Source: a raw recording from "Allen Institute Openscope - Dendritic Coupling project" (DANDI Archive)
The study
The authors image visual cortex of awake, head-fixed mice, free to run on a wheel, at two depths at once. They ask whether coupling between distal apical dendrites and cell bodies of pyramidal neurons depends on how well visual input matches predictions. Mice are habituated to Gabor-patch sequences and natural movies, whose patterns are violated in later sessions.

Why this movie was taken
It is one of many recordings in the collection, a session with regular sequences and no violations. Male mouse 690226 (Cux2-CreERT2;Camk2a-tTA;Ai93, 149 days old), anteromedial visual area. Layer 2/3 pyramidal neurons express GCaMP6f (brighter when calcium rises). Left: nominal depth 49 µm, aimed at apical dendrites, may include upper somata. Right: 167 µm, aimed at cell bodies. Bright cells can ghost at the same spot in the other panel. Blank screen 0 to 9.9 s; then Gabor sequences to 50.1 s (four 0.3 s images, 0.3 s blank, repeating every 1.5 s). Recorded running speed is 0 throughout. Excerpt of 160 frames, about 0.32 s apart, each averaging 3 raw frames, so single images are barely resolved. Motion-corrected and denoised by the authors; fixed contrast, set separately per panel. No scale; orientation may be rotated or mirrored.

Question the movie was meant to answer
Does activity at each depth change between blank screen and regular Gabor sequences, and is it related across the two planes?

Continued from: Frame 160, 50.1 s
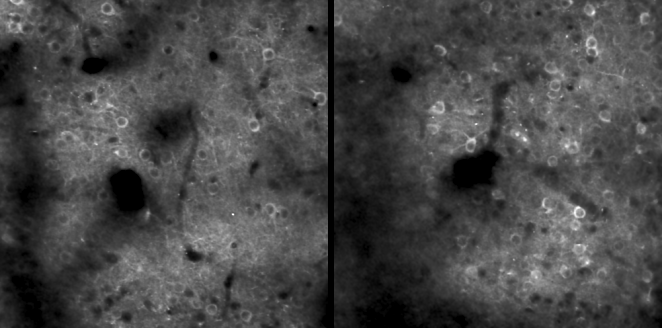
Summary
Layer 2/3 pyramidal neurons receive local input near the soma and long-range input on apical tufts. Spikes and dendritic events both admit calcium, which GCaMP6f reports. Throughout the movie, a few neurons fired strong transients while most somata and the neuropil barely changed.

On the blank screen, two deep neurons burst at 2.5-5.4 s with their dendrites and with shallow segments that are probably their tufts. A shallow neuron beside the vascular band fired with the same branches at 3.8, 9.8, 13.6 and 22.4 s.

Many cells at both depths brightened at 10.1-10.4 s, after the Gabors began, but most later cycles did not repeat this. One shallow pyramidal neuron burst repeatedly, including at 20.8, 35.6 and 47.9 s, while a separate tuft around it flared mostly when its soma was quiet or quieting (10.4, 16.7, 27.4, 34.4, 45.1 s). A deep corner neuron fired again with its tuft at 17.0 s, and another cross-plane event peaked near 42.2 s. Dendrites usually dimmed before somata. At 50.1 s most cells were near their starting state.

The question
The movie answers this partly. The overall event rate did not visibly change: counting detected rises, the 9.9 s blank held 29 in the shallow plane and 26 in the deep plane, inside the range of equally long Gabor windows (13-32 and 21-40). With one short blank, a modest change cannot be judged. The first Gabors stand out, with about nine rises in each plane within 0.75 s against one or two in a typical later cycle; the cycles at 20.4 and 41.4 s are weaker candidates.

Three deep neurons probably share events with shallow tufts (2.5, 4.4 and 17.0 s; 3.8-5.4 s; 41.9-43.5 s), though no connection is visible. Many other events appear at one depth only (9.8, 14.2, 27.4-28.0, 48.2 s). Shallow somata and ghosts complicate "dendritic" activity. With no violations shown, prediction-dependent coupling cannot be tested.

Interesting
First, the shallow pyramidal neuron seems to follow the Gabor cycle while skipping most cycles. Its eight rises (near 12.9, 14.8, 20.5, 31.2, 35.6, 38.8, 41.6 and 47.9 s) all start within about 0.6 s of a cycle start, which random timing would rarely give (p about 0.002). Deep events as a whole show no preferred phase, and in a natural-movie session of this mouse none of six comparably active sources fitted a 1.5 s cycle. It may prefer the first images, with internal state gating each response. It was chosen as the most active cell, and was also bright at 0.3 s on the blank, so many more cycles with the images shuffled should test it.

Second, the tuft around that neuron is active while its soma is quiet. Its arc and fork rise together (correlation 0.96) but not with the soma (-0.27). In layer 5 neurons, tuft transients are widespread and highly coupled to the soma [PMC6974354], which, if similar here, favours another neuron's tuft (fairly confident); local dendritic spikes are less likely. Sparse labelling, or a fast volume scan tracing the branches to their soma, would decide.

Third, a beaded process flares near 1.3, 8.8, 13.6, 23.6, 26.8, 31.5 and 39.4 s, often beside a quiet soma, and stays dim during the soma's 20.8, 35.6 and 47.9 s bursts. It is probably another cell's axon (fairly confident). Tracing it, or stimulating the neuron alone by two-photon optogenetics, would settle this.

